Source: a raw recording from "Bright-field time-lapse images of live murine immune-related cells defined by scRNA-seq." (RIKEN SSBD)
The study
The depositors filmed single live mouse cells in bright field (Nikon Ti2-E, 20x objective), then isolated each with an automated cell picker and assigned its type by single-cell RNA sequencing. One set covers three cell lines (T cell, leukemia, hematopoietic progenitor); the other covers primary peripheral blood mononuclear cells (CD4+ T, CD8+ T and B cells).

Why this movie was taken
It is one of many recordings made to pair live images with a sequencing-defined cell type, and was not chosen for any event. It shows one primary blood CD8+ T cell. There is no fluorescent marker: grey levels are optical contrast and depend on focus. One focal plane, 30 frames, 1 min apart, 0 to 29 min. The field is 32 x 32 µm, enlarged 4x to 400 x 400 pixels (0.08 µm per pixel as shown; original 0.32 µm, which limits real detail), with fixed contrast and no frames dropped or averaged. The crop appears to be re-centred on the cell in each frame (inferred), so travel cannot be read. No treatment, stimulus or control is recorded; medium, temperature and substrate are unknown.

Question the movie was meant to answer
What do the outline, size and internal texture of this cell look like over 29 minutes, and do they change?

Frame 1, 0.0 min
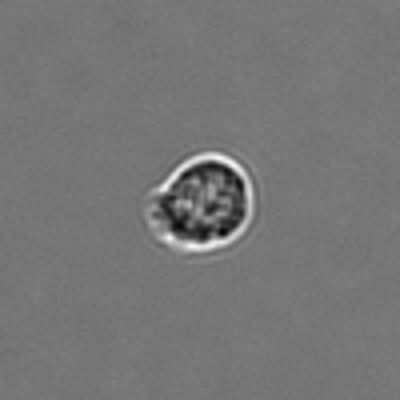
This CD8+ T cell is a small blood lymphocyte whose nucleus normally fills most of the cell, leaving a thin shell of cytoplasm under an actomyosin cortex. In other work, resting T cells in suspension stay nearly round because cortical tension balances internal pressure. They polarise when actin polymerises or the cortex weakens on one side, typically with a lamellipodium or bleb in front and a myosin-rich uropod behind. Such cells patrol for antigen and kill targets once activated. With no stimulus recorded, this movie can probe only how the cell's shape, size and texture behave over half an hour.

At the start the cell is intact and already asymmetric. Its compact body, roughly 7 to 8 µm across, is smoothly rounded over most of its circumference, as expected of a cortex under tension, but one side carries a low, paler protrusion about 1 to 2 µm deep where the sharp refractile border is interrupted. The protrusion's low contrast suggests thin, organelle-poor cytoplasm; it could be a lamellipodium, a bleb or a uropod, and one frame cannot decide. The mottled interior probably combines nuclear chromatin with overlying organelles, and no nuclear boundary can be resolved. The continuous border elsewhere gives no sign of lysis, though activation state cannot be judged.

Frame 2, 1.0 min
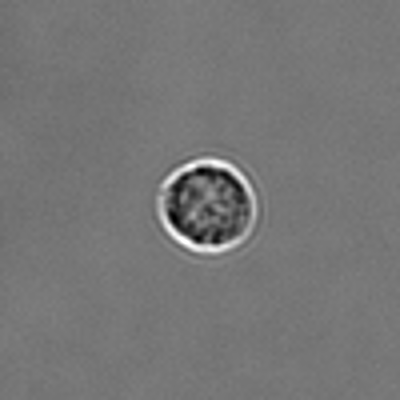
The T cell has become nearly round within one minute, most simply because it pulled its protrusion back into the body. The pale projection is gone, and the sharp border now runs almost all the way around a body about 8 µm across. Only a small, faint break remains on the side where the protrusion stood, which weakly favours retraction in place.

In other cells, a bleb retracts over tens of seconds to a couple of minutes as actin and myosin reassemble beneath its membrane and contract. That timing fits, but a collapsing lamellipodium would too. A stable uropod is now less likely, unless the cell rolled and hid the protrusion above or below its body. The mottled interior has also rearranged, which could reflect rolling, organelle movement or a focus shift, so rotation stays open. The restored round outline suggests that cortical tension is intact, with no sign of swelling or lysis.

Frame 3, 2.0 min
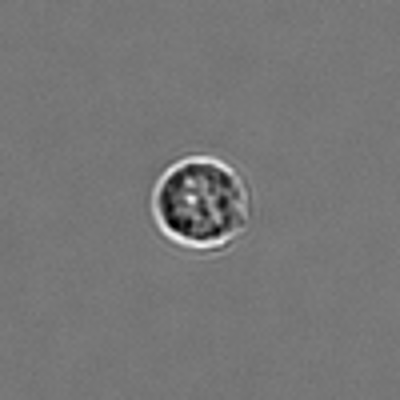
The T cell's cortex is again uneven: a shallow, pale bulge now occupies about a fifth of the circumference, roughly opposite the small break seen a minute ago, which has closed. Along this stretch the sharp border gives way to a low-contrast zone about 1 to 1.5 µm deep, while the rest of the cell stays smoothly rounded and its width is still nearly 8 µm.

The cell may have let its cortex yield, or polymerised actin, at a new site, which would suit transient blebbing or weak ruffling better than a fixed front-rear axis. Alternatively, a loosely attached cell rolled and carried one persistent protrusion back into view. That keeps a uropod possible and makes last minute's retraction less certain. The mottling has rearranged again and two bright spots have appeared inside; these could be vesicles or granules brought into focus, so they fit rolling without proving it.

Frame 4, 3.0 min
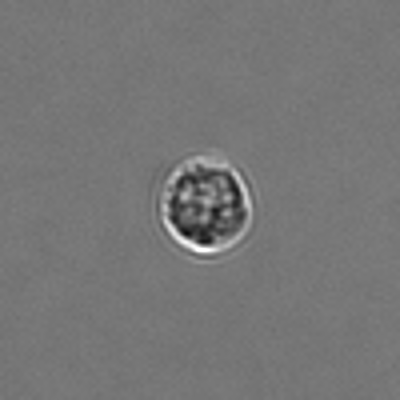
The T cell's cortex remains restless. The bulge of a minute ago has given way to a smooth, sharp border, while a pale cap about 1 µm deep now stands roughly a quarter of the circumference away. Beside the cap, the border on the flank away from the old bulge has become thin and beaded, so the altered stretch covers perhaps a third of the outline. The body has also become slightly longer toward the cap (about 8 by 7 µm).

The cell is probably retracting one weak or actin-rich patch while another expands, as in blebbing or ruffling that shifts around the periphery. A simple quarter-turn in the image plane fits less well, because the interior spots and dark patches did not turn with the cap. Tumbling out of plane, carrying one persistent protrusion, remains possible. The beaded flank could be fine ruffles or a tilted edge leaving focus. Nothing suggests swelling or lysis, and no stable front is established.

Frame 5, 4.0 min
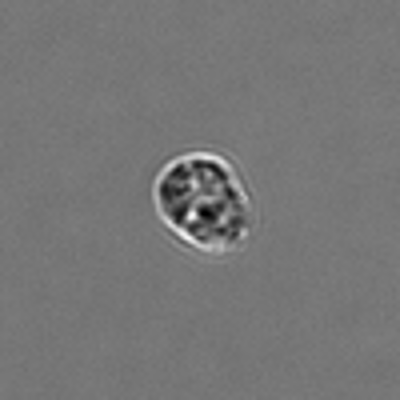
The T cell has become more strongly asymmetric, which suggests that its scattered cortical activity has gathered at one end. It is now an ovoid of about 9 by 7 µm, with a broad, smooth pole and straightened flanks narrowing toward an irregular pole. The cap and beaded flank of a minute ago have given way to a sharp border. The altered stretch now lies well over a quarter-turn from the old cap, where the border is faint, broken and beaded.

The cortex has probably tightened around the broad pole while yielding or ruffling at the narrow one. This pole could be an early leading edge or a uropod; without readable travel, the frames cannot say which. Small dark and bright structures reach into it, so it is not simply a clear, organelle-free bleb. The interior has again been redistributed, so an already elongated cell tumbling into the image plane could produce the same change. One frame does not establish lasting polarity.

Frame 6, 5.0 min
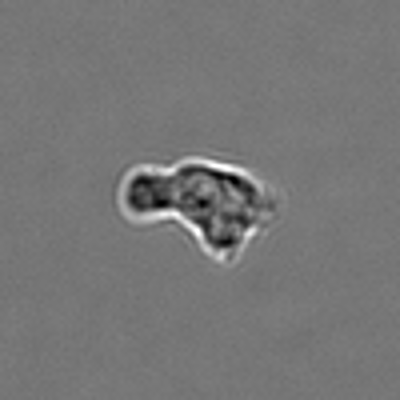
The T cell has abandoned its compact form and strongly polarised within a minute. It now spans about 13 µm, with a rounded knob 4 to 5 µm wide joined by a neck to a broader, angular body. Its silhouette is roughly 40 to 50% larger than a minute ago. Because a stretched or flattened body shows more outline for the same contents, this gain does not require swelling, and volume cannot be read from one plane.

The knob extends from the side of the former smooth pole and keeps a sharp, continuous border, as a contractile, myosin-rich uropod would. The opposite end has broadened into a pointed corner and a faint, frayed margin, probably actin-driven ruffles or a thin lamellipodium. This "hand-mirror" form resembles T cells migrating through collagen in other work (PMC2276041), and favours the irregular pole as the front. A large bleb at the knob remains possible, and travel cannot confirm direction.

Rolling could have brought hidden length into view, but rolling of an unchanging round or ovoid cell no longer explains the sequence. Cortical activity here probably includes real polarisation, though its persistence is untested.

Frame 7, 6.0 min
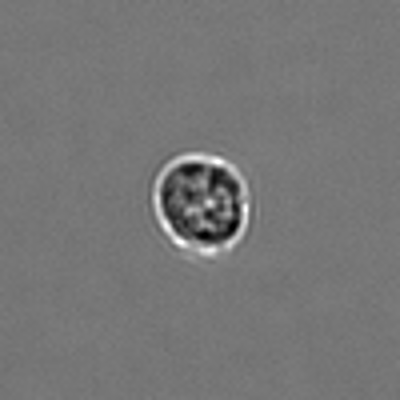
The T cell has lost its hand-mirror shape within a minute, so the polarisation was a brief excursion, not a stable front and rear. Knob, neck and angular frayed end are all gone, and the cell is a smooth, nearly round body 8 to 9 µm across. Its projected area has fallen by about a fifth, as expected when a stretched body rounds up and thickens, so the loss of outline is no sign that material was shed.

Myosin-driven cortical contraction, with actin disassembly in the extensions, would explain the rounding. Shortening by about 4 µm in a minute also suggests weak adhesion, if the cell was attached at all. An elongated cell tipped end-on could look compact too, but the smooth outline and its still generous width fit the angular, narrow-necked body poorly.

The border is slightly notched on one flank and broken at one pole, where a faint fringe persists, perhaps a small ruffle. The interior is again rearranged. The largely continuous rim suggests an intact cell, making a damage-related bleb less likely for the knob.

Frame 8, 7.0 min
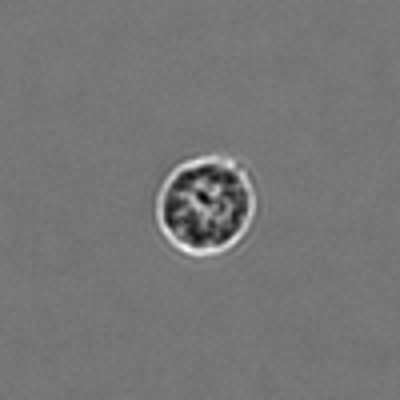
The T cell has held its rounded form, so the contraction that ended the hand-mirror shape has lasted at least a minute instead of leading straight into another extension. Its body is still about 8 µm across and slightly closer to circular. The broken pole and its fringe have been replaced by a smooth border, and the flank notch has closed, probably as the cortex drew in the last small ruffles and evened out its tension.

One weak spot remains: a narrow gap with a small bright bead, on nearly the opposite side from the old broken pole. It could be a tiny ruffle or the start of a bleb. In-plane rotation cannot easily explain it, because the old notch and broken pole did not shift together.

The interior has changed to a finer mottle with a dark central spot, through rolling, organelle movement or focus. If the cell did roll, its still-round outline argues against a hidden elongated body and supports true rounding.

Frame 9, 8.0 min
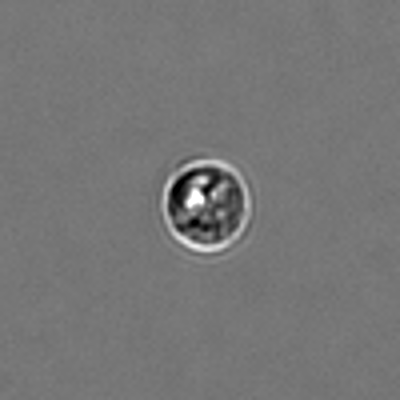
The T cell has closed the last gap in its outline, so the weak spot did not grow into a visible bleb there. A continuous, sharp border now encircles a body about 7 to 8 µm across, roughly 8% narrower than a minute ago. The cortex has probably drawn in further, making the cell more compact and perhaps taller; a focus shift could account for some of the narrowing, so loss of volume is not established.

The interior has changed more than the outline. The fine mottle and dark central spot have given way to an intense, off-centre patch almost 2 µm wide, flanked by a dark crescent under the nearby cortex. A knob or fold above or below the focal plane could concentrate light this way, as could a vesicle or organelle cluster brought into view by rolling. An out-of-plane protrusion would leave the silhouette round and slightly smaller, as it is now, so the cell may be partly elongated along the line of sight. The intact rim shows no sign of lysis.

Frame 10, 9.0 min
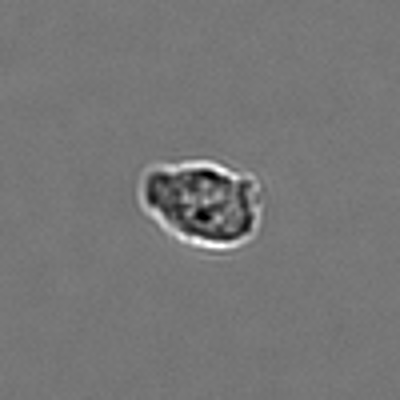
The T cell is polarised again, four minutes after its hand-mirror form, so that excursion was not a single event. It has gone from a round outline to about 10 by 7 µm, with a blunt lobe at one end and a small frayed fringe, about 1 µm deep, at the other. The projected area is about 30% larger than a minute ago, when the outline was unusually small, but only about a tenth larger than the minute before that. This fits a cell that has laid itself out in the plane better than swelling.

The blunt lobe, set off by a shallow shoulder, could be a uropod and the fringe actin-driven ruffling at a front, but neither identity nor direction of travel can be tested. The lobe's softer border suggests that it lies partly out of focus.

The intense patch has vanished, and the lobe emerges on the side where it lay. The cell may therefore have tipped a hidden protrusion into the plane, instead of building one within a minute, so it may have been partly elongated and standing on end at 8 min. New cortical contraction and protrusion remain equally possible.

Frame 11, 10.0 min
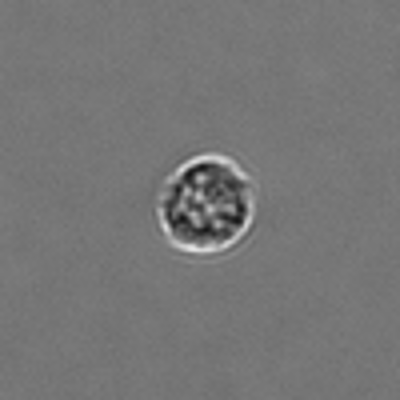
The T cell has rounded up again, so its second polarised excursion, like the hand-mirror form, was gone within a minute. It has shortened by about 2.5 µm along its former axis and widened by about 1 µm across it, leaving a body 8 to 8.5 µm in diameter. Its projected area is about 12 to 14% smaller, a loss that rounding and thickening can explain without shedding material. The cell has probably drawn its contents back into the body through cortical contraction and actin disassembly at the ends.

The border remains faint and broken where the blunt lobe stood, and slightly stepped near the former fringe. These marks favour retraction in place. Tipping on end is less supported than at 8 min, because the intense interior patch has not returned, but it is not excluded: the interior is rearranged again, with the dark spot replaced by several small bright ones, through organelle movement, rolling or focus. Repeated elongation and rounding suggests an intact, responsive cortex that has not stabilised a front.

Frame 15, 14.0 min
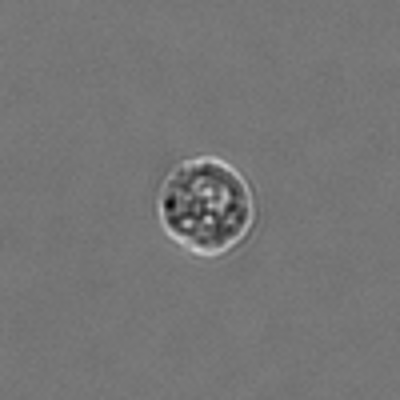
The T cell has stayed compact for four minutes, its longest stretch since the first hand-mirror form without an elongated excursion. The hand-mirror and blunt-lobed forms came four minutes apart, but no third followed on that schedule, so these polarisations look irregular, although one shorter than a minute could be missed.

The cortex is probably holding enough tension to contain local pushes. One pole narrowed into a shallow, pale cap at 11 min, the body became slightly oval at 12 min, and it was roundest at 13 min. It is now about 8 µm across, with a blunt corner. The border has also lost much of its contrast since 10 min, and its faintest stretch has stayed on the same flank from 11 min while the interior rearranged, so focus or tilt explains this faint edge better than ruffling or a yielding cortex.

The interior rearranged every minute, from stripes at 13 min to discrete bright spots and a dark spot beneath the cortex now. Organelle movement, focus or rolling could explain this. If the cell rolled, its repeatedly round outline favours a truly compact body over an elongated one standing on end. The outline gives no sign of lysis.

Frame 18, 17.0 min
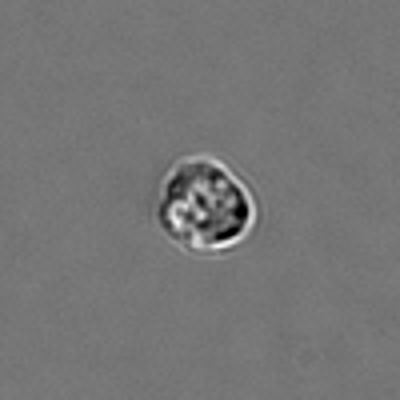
The T cell ended its compact pause by resuming protrusive activity, then partly rounded up again. At 15 min its body was still round but carried a small frayed tuft. By 16 min it was an oval of about 8.5 by 6.5 µm with a ragged pole and a tiny knob, roughly a quarter-turn from the tuft's position. It is now a blunt, rounded triangle about 8 µm across.

The tuft and knob were probably actin-driven ruffles or small blebs, with contraction shortening the cell over the last minute. The weak side has stayed put since 16 min, as has the sharp border with its dark subcortical patch on the far flank. This fits retraction in place, but only weakly: the cell's edge and interior have been unevenly contrasted in much the same direction since 11 min, so tilt or focus may hold that pattern still even if the cell rolls.

A bright curved structure nearly 2 µm wide now sits just inside the weak, notched margin. It may be the withdrawn protrusion folded over the body, or a vesicle. This asymmetry has lasted a minute, too briefly to establish a stable front.

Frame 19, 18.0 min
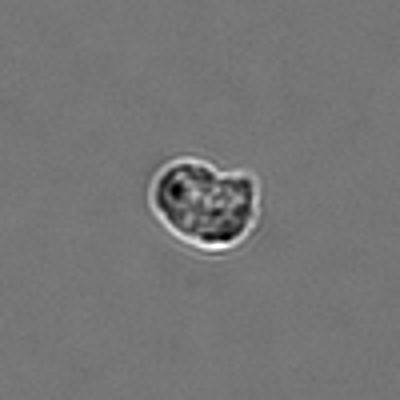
The T cell has moved its cortical activity to another side, so the weak margin seen at 16 and 17 min was not a lasting front. That margin is now smooth and sharply bordered, and the bright curved structure inside it is gone, as if a folded protrusion had been absorbed, though it may have left focus.

On roughly the opposite flank, a cleft about 1 µm deep separates a rounded lobe from a newly angular shoulder, making the cell kidney-shaped and about 9 µm long. The cortex probably contracted locally at the cleft while actin or pressure pushed the shoulder outward. The projected area is about 10 to 15% larger, which a flatter, longer body can supply without swelling, and a one-sided indentation alone gives no sign of division.

A dark subcortical patch persists close to its former position, away from the cleft, but no single in-plane turn carries the old weak margin to the cleft. Rolling could still have revealed an existing fold, and might explain the new dark spot in the lobe.

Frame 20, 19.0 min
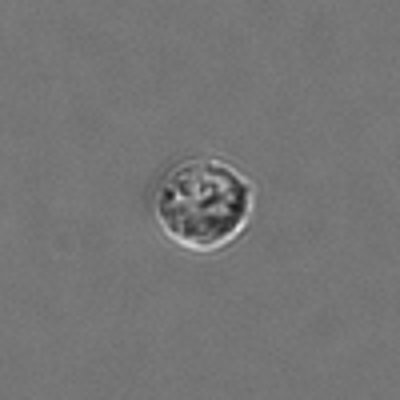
The T cell has erased its cleft within a minute, so the kidney shape was another brief deformation and not the start of a lasting constriction. Lobe and shoulder have merged into a nearly round body about 8 by 7.5 µm, with only a slight corner left where the shoulder stood. The cortex probably relaxed at the cleft, letting internal pressure fill it, while tension drew in the two ends.

A dark spot remains near the same flank as the one in the former lobe, now closer to the margin, which favours rounding in place if it is the same structure. The dark subcortical patch has gone and a different flank is now dark, so partial rolling or organelle movement remains possible.

Over the old lobe the border has become thin and faint, ending at a small gap. This edge may be a thinner, ruffling margin, but weaker contrast across the cell suggests a focus shift or tilt, so local cortical weakening is not established.

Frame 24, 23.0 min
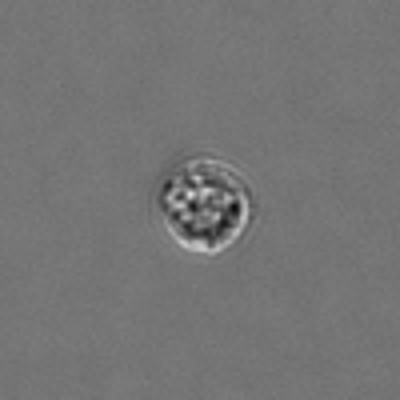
The T cell went through another brief elongation and rounded up, again without settling on a front. At 20 min it was a compact body a little over 7 µm across with a beaded tuft about 1 µm deep, probably actin ruffles or tiny blebs. A minute later the tuft had gone and that side tapered to a smooth point, while the opposite pole was ragged and knobbly in a cell about 8.5 by 7 µm. By 22 min cortical contraction had probably drawn the taper in.

The ragged flank has kept a broken, poorly rimmed border from 21 to 23 min, but this is weak evidence for lasting ruffling. The border has been faintest toward that general side and brightest toward the opposite one in most frames since 11 min, while the interior rearranged and the cell changed shape. A tilted or slightly defocused edge would do this; small knobs may still be real.

The cell is now compact, about 7 by 8 µm, with a pale band beneath one faint border, perhaps thin cytoplasm or a shallow bleb. Rolling remains possible, and nothing suggests lysis.

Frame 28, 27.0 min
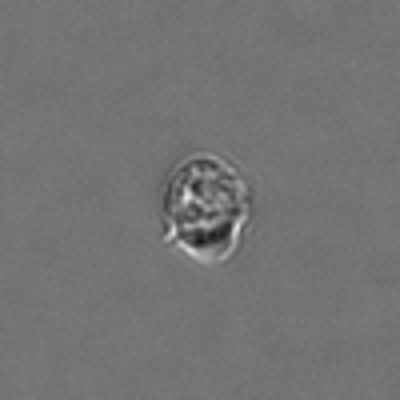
The T cell has started another protrusive episode, this time building on one pole over successive minutes. At 24 min it was compact and nearly round. A bright tuft rose on one flank at 25 min and was gone a minute later, while the pole roughly opposite narrowed, then tapered to a beaded tip by 26 min. That pole now bears a smooth, pale cap about 1.5 µm deep and 4 to 5 µm wide, set off by shoulders, and the cell is about 9 by 7 µm.

The shared position of taper and cap favours growth in place over tumbling, although the interior was rearranged again. The cap's smooth edge and lack of granules suggest organelle-poor cytoplasm, pushed out as a bleb or spread as a lamellipodium; the dark band at its base may mark the edge of the cell body. A small spur at one shoulder could be a ruffle or membrane fold. Two minutes of activity there is not yet a stable front.

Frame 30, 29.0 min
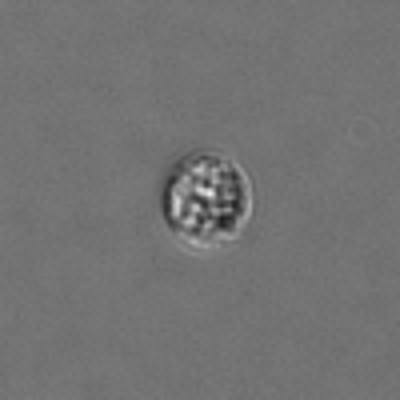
The T cell has withdrawn its newest protrusion, so the pole that built up from 25 to 27 min did not become a stable front. By 28 min the cap and spur were gone, leaving a smooth oval of about 8 by 7 µm. Speed and smooth outline suit a bleb pulled in by new cortical actomyosin, though a collapsed lamellipodium remains possible. The dark band beneath the same border survived, but that side has often been the darkest since 11 min, so the band hardly separates retraction in place from tumbling.

The cell is now rounder, about 7 to 8 µm across. Its border is the faintest of the whole recording, stepped at that pole and dark on one flank, so tilt or defocus probably accounts for much of its raggedness and for the coarser interior; residual ruffling or rolling could add to both.

Over 29 minutes the outline repeatedly elongated and returned to a compact form. The compact outline looks slightly smaller late on, but border contrast faded as well, so shrinkage is not established; there is no sustained swelling or visible lysis. This suggests a live, contractile cortex without lasting polarity; activation and migration remain untested.

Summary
This CD8+ T cell behaves as a pressurised body held by a contractile actomyosin cortex. Where the cortex yields or actin polymerises, the edge pushes out, and contraction then probably restores the compact form. This mechanism comes from other work, as no molecule was labelled here.

The cell began with one shallow protrusion, nearly lost it by 1 min, and showed altered edges at new sites at 2 and 3 min. It narrowed at one pole at 4 min, then stretched to about 13 µm in a hand-mirror form at 5 min and was compact at 6 min. A second elongation, to about 10 µm, appeared at 9 min and was gone at 10 min. After a compact pause to 14 min, the cell showed a tuft and knob (15 to 16 min), a cleft (18 min), a taper (21 min) and a capped pole (27 min), becoming more compact after each episode. It ended compact at 29 min, without lasting polarity, sustained swelling, division or visible lysis.

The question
The movie answers the question clearly for outline, and only partly for size and texture. The outline changes repeatedly and reversibly: smooth and rounded at 1, 8 and 13 min, elongated at 5, 9 and 27 min, and indented at 18 min. The compact cell is about 7 to 8.5 µm across. Projected area rises with length in the two large excursions, by roughly 40 to 50% at 5 min and 30% at 9 min, and falls back as the cell rounds. Stretching or flattening can do this at constant volume, but volume cannot be measured in one plane. The compact outline looks slightly smaller late in the movie. Border contrast fades too, as it does in a round CD4+ T cell from the same dataset, so shrinkage is not established.

The mottled interior rearranges almost every minute, with an intense patch at 8 min and coarse texture at 29 min. Other T cells of the dataset that stay round also rearrange their mottle between frames, so this texture does not report shape change. Organelle movement, rolling and focus cannot be separated. One cell with no recorded stimulus also cannot show whether any feature is typical of CD8+ T cells.

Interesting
1. Polarised shapes collapsed within about a minute (5 to 6, 9 to 10 min). A second CD8+ T cell of the dataset stayed elongated, about 11 to 18 µm, for roughly its first 13 minutes, so such cells can hold polarity longer. In other work on naive human CD4+ T cells, CCL21 gave stable polarity, even without adhesion, while serum gave only transient polarity (PMC10562802). The cell here may therefore lack a sustaining cue rather than adhesion alone. I am fairly sure of the shape changes, but tumbling may contribute. Imaging actin and myosin in 3D every few seconds, with and without chemokine and ICAM-1, would test this.

2. One pole tapered at 26 min, bore a smooth cap at 27 min and lost it by 28 min. The shared site suggests local growth and retraction, probably of a bleb; in other cells blebs expand in 10 to 30 s and retract in 1 to 2 min (PMC4632591). The dark band beneath adds little, because that side of the cell was often darkest after 10 min. Confidence is low to moderate. Membrane and actin labels would show whether the cap first lacks cortical actin; inhibiting myosin or Arp2/3 would separate bleb from lamellipodium.

3. Later excursions were shorter: about 13 and 10 µm before 10 min, but 8.5 to 9.5 µm afterwards. The second CD8+ cell also rounded up, at about 14 min, and later made only brief protrusions. Both cells may have been settling after handling, cooling or responding to light, though the cells that stayed round cannot show this. Confidence is low, with few events in two cells. Longer recordings of many cells at controlled temperature and varied light dose would test it.

